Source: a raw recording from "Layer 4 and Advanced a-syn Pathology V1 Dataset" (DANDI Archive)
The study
Alpha-synuclein preformed fibrils, which seed Lewy-like aggregates, were injected into mouse primary visual cortex (V1), and neuronal calcium was imaged there in vivo: in layer 4 at 3-6 months after injection, and in another mouse line at a later stage.

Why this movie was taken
It is one of many runs collected to follow neuronal activity over months; it was not chosen for what it shows and may be uneventful. Live Scnn1a-Cre:GCaMP8s mouse 1004, 3 months after injection; the file does not say whether it got fibrils or was a control. Spontaneous run. Two-photon imaging of GCaMP8s, targeted mainly to layer 4 excitatory neurons; it brightens when they fire and does not label aggregates. Left: fluorescence, fixed contrast. Right: same field, dF/F against each pixel's 30th percentile in this clip, 0% (black) to +76% (white); fine speckle is noise, embossed edges are tissue motion. Raw rate 10 Hz, 4 raw frames averaged per frame (0.4 s apart); 150 frames, 0 to 59.6 s, from raw frames 2321-2920 of 3000. Rigidly aligned, smoothed. Bleaching not corrected. Scale and depth not recorded; the picture may be rotated or mirrored.

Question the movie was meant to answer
What spontaneous activity, if any, do the labelled V1 neurons show over this minute, and how is it distributed across cells and time?

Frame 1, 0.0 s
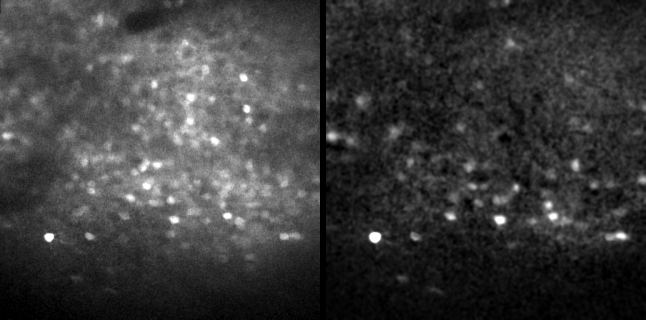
The labelled cells are mainly layer 4 excitatory neurons of mouse primary visual cortex, the main recipients of visual thalamic input, which they relay largely to layer 2/3. Spikes open voltage-gated calcium channels and GCaMP8s brightens as it binds the calcium; pumps, exchangers and buffers then bring it down. In layer 2/3 of V1 the sensor's half-decay after a stimulus ends has a median near 0.14 s (PMC10060165), so a signal lasting seconds needs repeated spikes. With no stimulus programmed, firing would come from thalamic drive, recurrent excitation and arousal state. The run asks how that firing is shared among cells; in somatosensory cortex, fibril-seeded alpha-synuclein raised spontaneous activity and synchrony of layer 2/3 neurons (PMC8643497), but this animal's treatment is unknown and aggregates are unlabelled.

The network is already active, and unevenly so. Perhaps a dozen or two somata stand clearly above their own baselines, several near or beyond the top of the dF/F scale, mostly in one part of the field, while most neurons sit near baseline. Some of the brightest somata in raw fluorescence show almost no dF/F, so they probably have high resting signal or strong expression rather than current firing. The dark oval is probably a blood vessel. One frame cannot separate a shared event from coincident independent firing.

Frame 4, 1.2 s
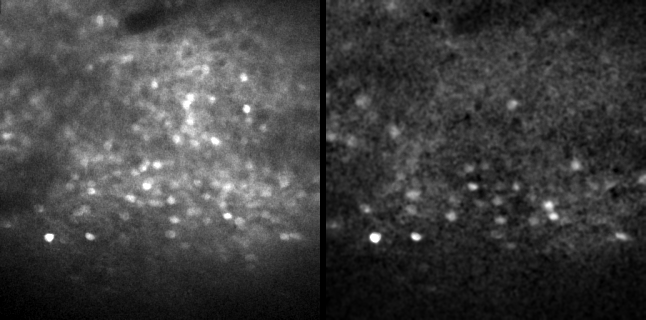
Neurons follow separate courses rather than rising and falling together. Along the edge of the active region, the soma next to the brightest cell jumps from weak to strong dF/F within 0.4 s and stays high, which fits a short burst of spikes loading it with calcium. Over the same second another strongly active soma fades to a modest signal, as expected when firing slows or stops and calcium is cleared. The brightest cell stays at the top of the scale, so its changes are hidden; it is probably firing repeatedly. These opposite trajectories argue against one shared event driving all the early activity.

By 1.2 s a soma in the quieter part of the field has lit up, and the tissue between somata brightens across the whole field, by about 5% dF/F within 0.4 s. Most somata that are bright at rest stand out from their surroundings about as before, so this lift is probably calcium in dendrites, axons and cells out of focus. The tissue does slip sideways slightly at 0.8 s, so movement may add to it.

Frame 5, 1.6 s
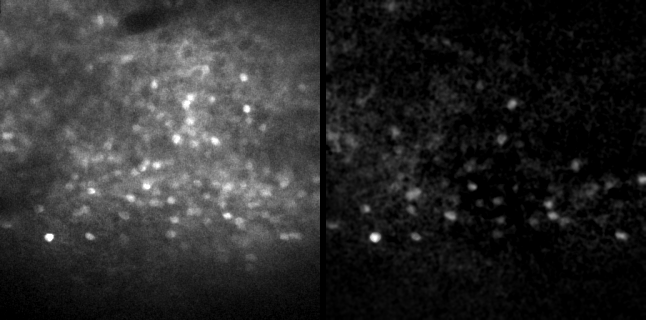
A brief field-wide lift in activity ends while individual neurons keep their calcium. The diffuse signal between somata collapses within 0.4 s across the field, most completely in the quieter part. The somata that are bright at rest keep their contrast through the fall and the tissue hardly shifts, so a return to a former focal plane explains it poorly. It was more probably a short wave of calcium in dendrites, axons and out-of-focus cells. GCaMP8s can follow so fast a fall, since its median half-decay in V1 is near 0.14 s (PMC10060165).

Individual cells still follow their own courses. The soma beside the brightest cell has dropped to a modest signal, so its burst was probably short. In the quieter part, the soma that lit up earlier remains active, and a second one below it now rises from near baseline against the falling background. That opposite change argues for its own spiking. The brightest cell remains near the top of the scale.

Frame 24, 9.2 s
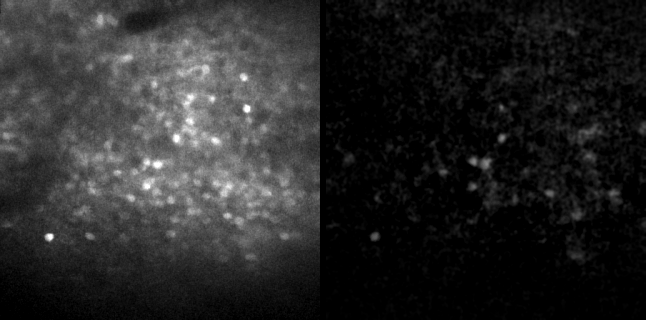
Individual neurons fire in separate episodes of different lengths, and the active set has largely turned over by 9.2 s. The brightest soma falls to near baseline by 4.0 s, jumps again at 4.8 s, peaks at 6.8 s and fades. So it clears calcium within seconds, and its high signal came from at least two bouts of firing. The soma that was just rising at 1.6 s stays strong until about 6.8 s, far longer than one calcium decay should last, so it probably fired repeatedly; this supports its own spiking. Two neighbouring somata peak together at 5.2 s, perhaps through shared input, then part: one peaks again at 6.8 s while the other declines. By 9.2 s another adjacent pair is modestly active.

The diffuse signal rises again at 4.0-5.6 s and is gone by 6.4 s. Recurring input to dendrites and axons is the likelier cause. The brightest cell is near its low point at 4.0 s, so the background alone does not set somatic signal.

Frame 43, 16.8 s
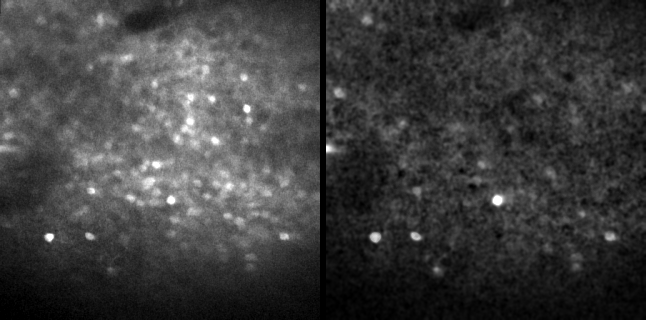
The network's activity passes from several local neurons to one that dominates. The brightest early cell fires a third bout, near the top of the scale at 12.4-13.2 s. At 12.4-12.8 s several neurons elsewhere rise within one sampling step of each other, including one at the site of the earlier adjacent pair, which had been building since about 10 s. Such close onsets fit shared input or local recurrent excitation. That soma then dims gradually through 16.8 s, slower than calcium clearance alone, so it probably kept firing at a falling rate. Another soma jumps from near baseline at 14.0 s to saturation by 14.8 s and stays there, a sustained or repeated burst. A separate cell fires briefly at 14.4-15.2 s.

At 16.8 s several peripheral somata jump within 0.4 s as the diffuse signal lifts across the whole field. The tissue is still in this frame, and somata bright at rest keep their contrast, so a network input reaching these cells and the surrounding neuropil together is the likelier reading. This differs from 11.6 s, when sideways movement is clear. A small depth change could still affect the faintest cells.

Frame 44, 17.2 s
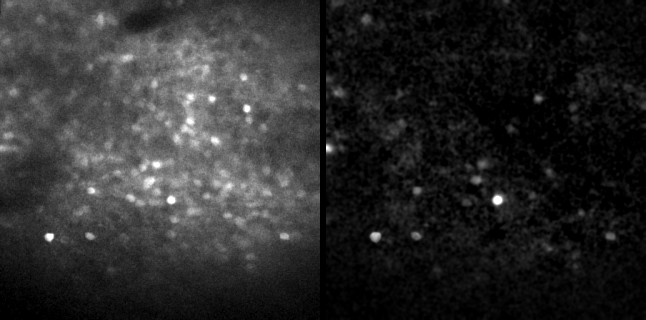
A brief shared event ends while the sustained neuron keeps firing. The diffuse signal collapses across most of the field within 0.4 s, and several peripheral somata that had lit up with it dim together. The lowest one nearly disappears, and two others lose much of their dF/F. The tissue does not measurably shift, and somata bright at rest keep their contrast, so a short common input followed by calcium clearance is likelier than a return to an earlier focal plane. The fall is within reach of GCaMP8s, whose median half-decay in V1 is near 0.14 s (PMC10060165). One peripheral soma stays strong, so its firing outlasted the event.

The saturated soma holds at the top of the scale, so its calcium load is its own, probably kept up by repeated spikes. Just beside it, a soma that was faint at 16.8 s rises to a moderate signal, and another farther away strengthens slightly. Because they gain while the background falls, modest new firing is plausible.

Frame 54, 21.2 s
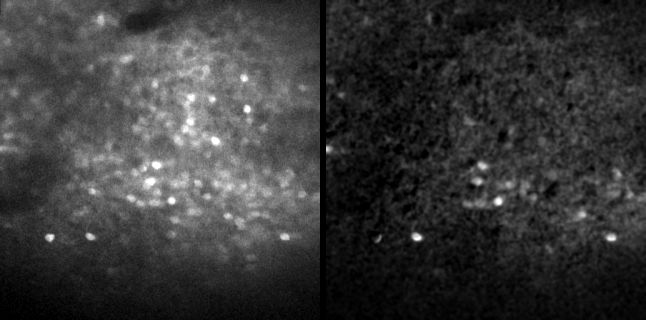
Firing narrows to almost one neuron, then a local group starts together. The sustained soma, near saturation since 14.8 s, weakens only slightly by 21.2 s. More than six seconds of high signal points to repeated spiking. The peripheral soma that stayed strong at 17.2 s fades to almost nothing by 20.0 s. It was already dimming at 18.4 s while the background rose, which supports real firing followed by calcium clearance.

At 20.0 s nearly all other somata and the diffuse signal are at or below baseline. At 20.4-20.8 s several somata near the persistent cell and one distant cell rise from that silence within two sampling steps, as diffuse signal returns on one side of the field. The tissue hardly moves in those frames, so a shared local input is plausible. By 21.2 s a slight sideways slip gives one soma a crescent-shaped edge, but it cannot have produced the earlier onsets. Two distant somata brighten with the background at 18.4 and 21.2 s, yet only one is bright at 20.4 s, so they are not simply locked together.

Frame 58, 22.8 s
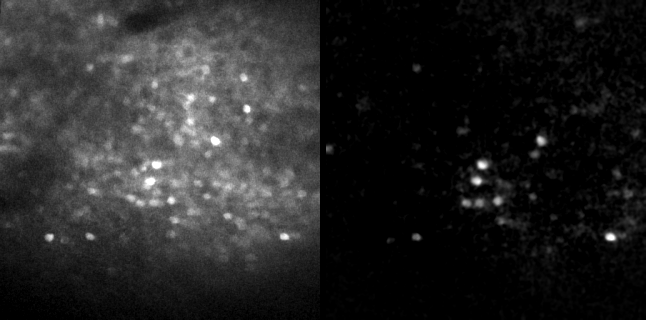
A local group of neurons keeps firing as the diffuse signal fades, which strengthens the case that their activity at 21.2 s was real. The diffuse signal falls unevenly and is nearly gone by 22.8 s, and the crescent-shaped soma edge has faded, yet two neighbouring somata in the central group climb to the top of the scale by 22.4 s. Their gain against a falling background fits repeated spikes adding calcium faster than it is cleared. They peak within about 0.4 s of each other, which fits a common drive. The strongest cell just below them at 21.2 s dims gradually, so it was probably slowing as they gained. Together this suggests shared local input or recurrent excitation with different timing in different cells, though neither is shown.

Nearby, two adjacent somata rise together to 22.4 s, then part: one fades at once, while the other strengthens through 22.8 s. The two distant somata also separate, one dimming to a modest signal and the other staying saturated, so the latter probably fires on its own course.

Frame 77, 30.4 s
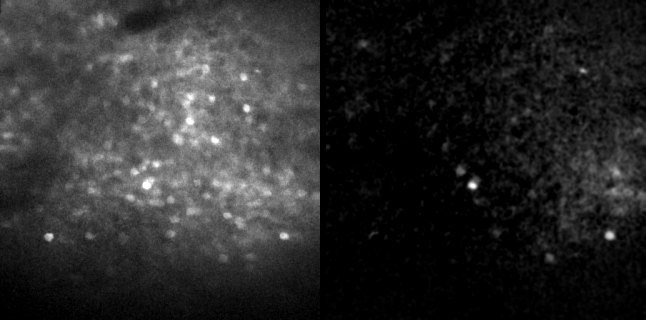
The central group falls silent in stages, and activity narrows to a few neurons with their own firing histories. The upper of its two bright somata dims steadily, is weak by 27.2 s and reaches baseline by about 29.6 s; the row below and the cell off to one side also fade. This takes several seconds, longer than simple calcium clearance, so firing probably tapered off. The lower site stays bright, but at 26.0 s an adjoining soma jumps from near baseline to near saturation within 0.4 s, with almost no diffuse signal. A separate neuron has taken over, so this persistence belongs to two cells, not one.

The distant saturated soma dims by 26.4 s, jumps back to the top of the scale at 27.6-28.8 s and weakens by 30.4 s, which fits separate bouts of firing. Its counterpart across the field peaks at 24.0-24.4 s, amid sideways movement, and is gone by 25.6 s.

At 30.4 s diffuse signal rises on only one side while the tissue stays still, so local neuropil input is the likelier cause. A modest soma beside the persistent site brightens outside that patch, making new firing plausible.

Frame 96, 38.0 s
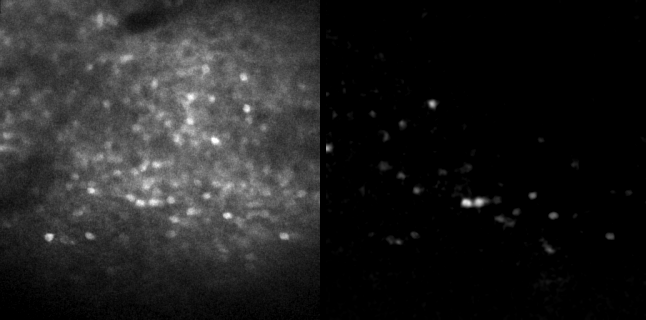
Activity moves from the persistent central site to a new pair of neighbouring neurons just below it. The old site weakens by 31.6 s as diffuse signal spreads across the field. One neuron of the new pair jumps to near saturation at 32.0 s; its neighbour gains about two seconds later, and both sit at moderate levels at 36.8 s. By 38.0 s both are strong again while the background is absent, which fits renewed spiking, perhaps through shared input or mutual excitation.

Other neurons follow separate courses. A soma toward the edge saturates at 30.8-31.6 s and then fades over several seconds; another, above the central group, jumps at 31.6 s and declines. The distant cell dims, peaks again at 34.4 s and declines, another likely bout. A soma in the quieter part jumps at 34.4-34.8 s and stays bright after the diffuse signal has gone, suggesting sustained firing.

The many modest somata at 38.0 s stand above a background at baseline in still tissue, so weak firing in several cells is plausible.

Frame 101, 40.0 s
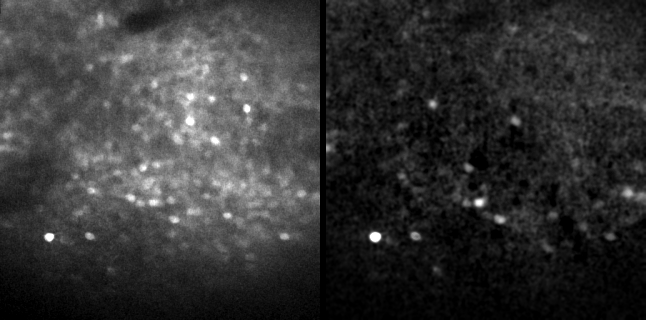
An isolated neuron far from the central group starts a strong burst while the central pair comes apart. Already bright in raw fluorescence at 38.0 s but with no dF/F, it jumps up by 38.4 s and stays at the top of the scale from 38.8 to 40.0 s. Its onset precedes the background rise, so this is real spiking in all likelihood, repeated enough to keep calcium high.

In the pair, one neuron fades to a weak signal by 39.6 s while its neighbour stays near saturation. Any shared drive therefore did not keep them firing together. A soma just below them strengthens by 39.6 s, and another above the group climbs gradually from 39.2 s, both plausible new firing. A third brightens only briefly around 38.8 s, fitting a short burst.

The diffuse signal stays low until 39.6 s, then lifts at 40.0 s, strongest on one side. The tissue does not shift measurably and resting-bright somata keep their contrast, so neuropil activity is the likelier source; the dark pits are then silent somata within active neuropil.

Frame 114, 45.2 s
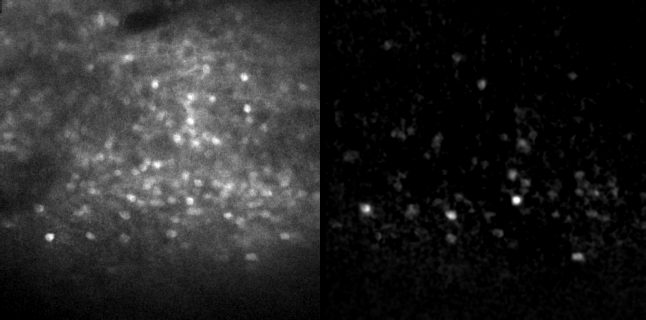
The network's active set is replaced around 44 s, the sharpest turnover so far, after a long field-wide lift. The diffuse signal stays raised from 40.0 to 44.0 s and is nearly gone by 44.8 s. The largest displacement of the field comes within the lift, near 42.0 s, so an arousal or movement bout may underlie both. Resting-bright somata mostly persist, but the silent structure also changes slightly across this time, so a small lasting focal shift may add to a real change in which cells fire.

The isolated neuron stays at the top of the scale until 40.8 s, holds a lower plateau to 43.6 s and has almost no dF/F by 45.2 s, so its firing probably tapered off. A previously inconspicuous soma nearby jumps from near baseline to saturation at 43.6 s and is still bright at 45.2 s, a burst of its own.

Two somata on the other side saturate at 42.4 s and then fade while the diffuse signal stays high, so their calcium follows their own firing. Two other cells reach the top of the scale at 44.0 and 44.8 s, the second with the background almost gone, which makes its spiking secure.

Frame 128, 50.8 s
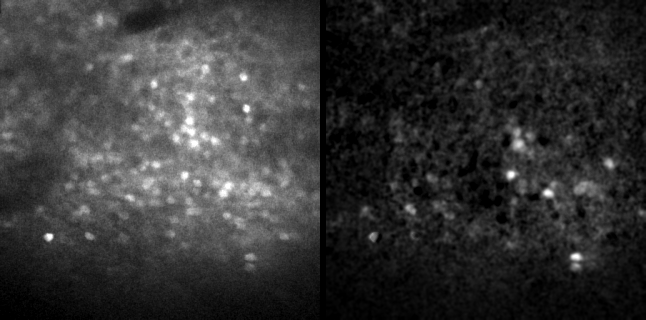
The network passes through a near-quiet spell, then a new set of neurons takes over. The three strongest somata of 45.2 s dim by 46.0 s, and the central one is almost gone by 48.0 s, which fits spiking that stopped or slowed while calcium was cleared.

Two touching somata in the upper central group brighten at 46.4-46.8 s, during a short diffuse lift. They remain bright at 47.2 s when that lift has gone and stay active through 50.8 s. Repeated spiking, perhaps from shared input, is well supported there. An edge soma nears saturation at 46.8 s and again at 48.0-48.4 s, weakens at 50.0-50.4 s and returns near the top at 50.8 s, probably further bouts.

From 49.2 s the diffuse signal returns. A soma in the lower right-central group climbs over about a second to a strong signal by 50.0 s, and one below the touching pair follows at 50.8 s. Both far exceed the background, so new firing is likely. The dark pits at 50.8 s are probably silent somata within active neuropil. The tissue also slips sideways slightly in that frame, so the weaker gains are less certain.

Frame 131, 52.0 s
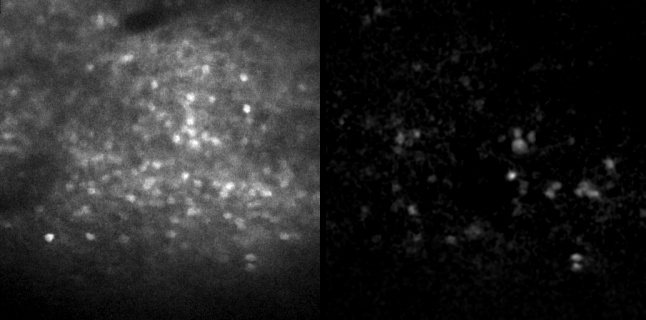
The active neurons are mostly winding down, and clearing diffuse signal separates somatic calcium from the background. The lower right-central soma, strong since 50.0 s, weakens slightly at 51.2 s while the diffuse signal is still high and more than halves by 52.0 s, as expected when a short burst ends. The central soma that followed it reaches the top of the scale at 51.2 s and is still moderately bright at 52.0 s, which fits firing that lasted longer. The edge soma also fades from near saturation, ending its latest bout.

The diffuse signal collapses mainly between 51.2 and 51.6 s with little displacement of the tissue, so a neuropil event ending is the likelier cause. The touching upper somata and a compact cluster beyond the short-burst cell keep moderate signal, and the cluster now resolves into several cells, so local activity is well supported there. Two raw-bright somata far from this group show ring-shaped dF/F at 51.2 s that fades with the background. Signal from surrounding neuropil or a slight displacement could make such a rim, so it is weak evidence of their own spiking.

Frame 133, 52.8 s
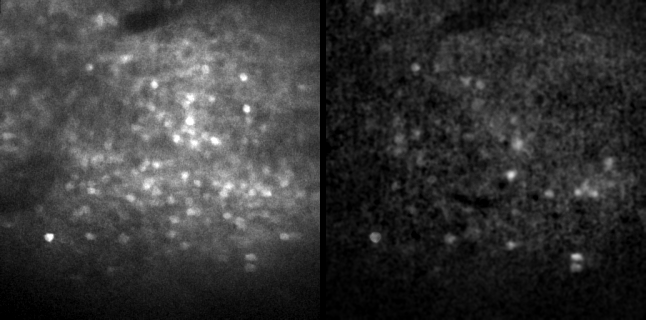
Diffuse activity returns across the field, and few neurons show convincing new firing. The diffuse signal is faint at 52.4 s and spreads across most of the field by 52.8 s, including the quiet upper region. The tissue stays nearly still, so calcium in neuropil and out-of-focus cells is the likelier source than a lateral shift. Some raw-bright somata brighten with it and others do not, and a dark crescent in the lower central tissue marks a place the lift leaves out. The modest new dF/F in the isolated raw-bright neuron and in a few upper somata rises with the background, so it is weak evidence of spiking, and a small depth change cannot be excluded for them.

The touching upper somata are steadier: the larger one keeps its signal above the background, while its two small neighbours sink into it, as when firing slows. The central soma below them and the edge site stay strong and gain slightly, so continued firing is plausible in both. The compact cluster keeps moderate signal.

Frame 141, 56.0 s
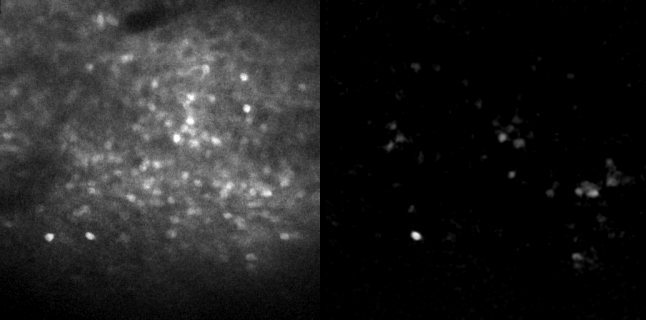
A neuron beside the isolated raw-bright cell fires in two bouts while most of the earlier active set winds down. Almost at background at 53.2 s, it is near the top of the scale at 53.6-54.4 s, drops to a modest signal by 55.2 s and is saturated again at 55.6 s, still strong at 56.0 s. Its raw brightness jumps too, while its bright neighbour shows only a faint ring, so repeated spiking is much likelier than a focus change.

The edge site fades by 54.0 s and the soma below the central group dims gradually after 53.6 s, fitting slowing fire and calcium clearance. The compact cluster peaks at 54.8 s as the background falls, and a central soma gains while its neighbour weakens, so some local firing continues.

Between 55.6 and 56.0 s the diffuse signal drops to baseline across the field. A fall this steep is close to the limit set by a median half-decay near 0.14 s for GCaMP8s in V1 (PMC10060165), and the tissue does not shift. A brief neuropil event ending is therefore the likelier reading, with several somata still active through it.

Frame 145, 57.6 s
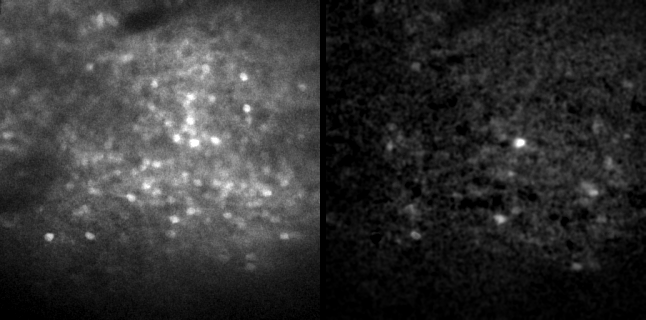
Activity passes between neighbouring neurons in the central group. The soma on the right of the pair strengthens from 56.0 s while its partner dims. It weakens slightly at 57.2 s and reaches the top of the scale by 57.6 s with a clear gain in raw brightness. Renewed spiking fits, and the opposite courses argue against one drive keeping both firing. A soma lower in the field, faint at 56.8 s, gains through 57.2 s against an almost empty background, so its new firing is well supported. The soma just above it peaks at about 56.8 s and fades.

The neuron beside the isolated raw-bright cell ends its second bout, nearly gone by 56.8 s, as expected when spiking stops and calcium is cleared. Its modest return at 57.6 s is weak evidence, because dF/F then rises across almost the whole field within 0.4 s. The tissue does not shift between these frames and resting-bright somata mostly keep their contrast, so a brief field-wide neuropil event is likelier than movement; the new dark pits are then silent somata. The compact cluster fades through 57.2 s, so its firing is probably slowing.

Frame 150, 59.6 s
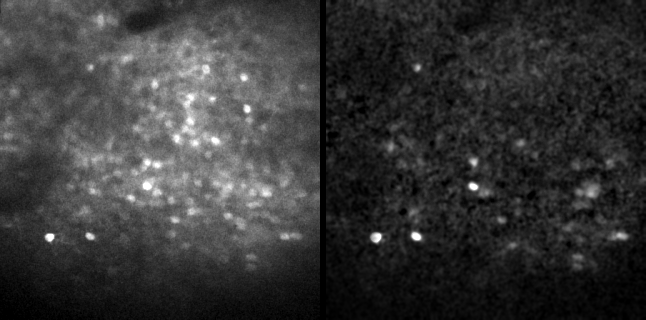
The network ends the minute as it ran through it, passing activity among a few neurons. The central soma stays near saturation through 58.0-58.4 s and falls to a modest signal by 59.6 s. The lower soma peaks at 58.0 s and declines to about half by 59.6 s, more slowly than calcium clearance alone, so its firing probably tapered off. Meanwhile one central neuron climbs from 57.6 s to a peak at 59.2 s and starts to dim, while its close neighbour, the cell that took over the central site at 26.0 s, jumps to saturation at 59.2 s. These onsets are staggered, and raw brightness jumps in the second cell, so real bursts are likely.

The isolated raw-bright neuron also fires. Its dF/F begins as a partial rim, suggesting some movement, but fills the soma by 59.2 s as raw signal grows. Its neighbour saturates only at 59.6 s, its third bout since 53 s, so any shared drive did not start them together.

Overall, the best-supported spontaneous activity is sparse, recurrent and locally overlapping. The diffuse rises look mostly like neuropil activity rather than movement, though this is not proven, and nothing here identifies an alpha-synuclein effect.

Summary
GCaMP8s reports calcium entering mainly layer 4 excitatory neurons when they spike. Its median half-decay in V1 layer 2/3 is near 0.14 s (PMC10060165), so signals lasting seconds suggest repeated firing. No stimulus was programmed, so drive probably came from thalamic input, recurrent excitation and arousal state, none of them measured here.

A dozen or two somata were active at 0 s, mostly in one part of the field, but they soon followed separate courses. The brightest faded by 4.0 s and returned at 4.8-7.6 s and 12.4-13.2 s. Activity then passed among small sets: one soma saturated from 14.8 s to about 20 s, central neighbours starting together at 20.4-20.8 s and peaking at 22.4 s, a single neuron from 26.0 s, a new pair by 38.0 s, an isolated neuron at 38.8-40.8 s. Around 44 s the active set was replaced more abruptly than at any other time. Touching upper somata then led at 46.4-50.8 s, another neuron fired bouts at 53.6-54.4 and 55.6-56.0 s, and several central and isolated cells were active again at 59.2-59.6 s.

Diffuse signal repeatedly rose and collapsed, often within 0.4 s, and mostly without measurable tissue displacement.

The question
The movie answers it for single cells. It clearly shows spontaneous activity in individual V1 neurons: sparse, recurrent, concentrated in the central and lower field, with neighbours overlapping but often staggered. Usually fewer than ten of 87 detected active sites are bright at once. The best evidence comes when somata brighten against little background: 22.4-22.8, 26.0, 38.0-38.4, 47.2 and 56.8-57.2 s. The saturated cell from 14.8 s shows sustained activity, and 53.6-56.0 s shows repeated bouts.

Shared activity is probable but less certain. The diffuse rises, as at 16.8, 52.8 and 57.6 s, add haze while silent bright somata keep their contrast. Their steps do not track displacement, and more somata are active when the haze is high. That fits population activity in neuropil and out-of-focus cells better than movement or a change in overall gain, but there is no calcium-insensitive channel to prove it. Saturated display, a within-clip baseline and one plane prevent firing rates or a reliable active fraction. Unknown treatment prevents any alpha-synuclein conclusion.

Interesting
1. Neighbouring neurons often overlap, then separate, as the 38.0 s pair does by 39.6 s. Shared input followed by different adaptation or inhibition could explain this. Confidence is moderate for separate courses and low for mechanism. Test with neuropil-corrected traces, lagged correlations over many runs against distance-matched shuffles, and targeted photostimulation.

2. At least one upper soma stays bright in raw fluorescence at 0.0, 16.8, 38.0, 52.0 and 59.6 s with little dF/F. It may be quiet with strong expression or high resting calcium, or fire so steadily that its activity enters the baseline. Confidence in the pattern is high, in its cause low. Test with targeted electrical recording, a calcium-insensitive co-label and repeated imaging.

3. Diffuse rises recur and are sometimes one-sided (30.4 s). In layer 2/3 of V1, neuropil signals are coherent over at least 200 micrometres and depend on brain state (PMC5519560), so arousal could drive them. Confidence in a neural contribution is moderate. Test with running, pupil and z-motion recordings plus a calcium-insensitive reference channel.

4. The turnover near 44 s follows a diffuse lift of about four seconds that includes the largest field displacement. A change of behavioural state could have recruited new cells, or the focal plane could have settled slightly elsewhere, since silent structure changed a little too. Confidence in the turnover is high, in its cause low. Test with locomotion and pupil records and a reference z-stack.

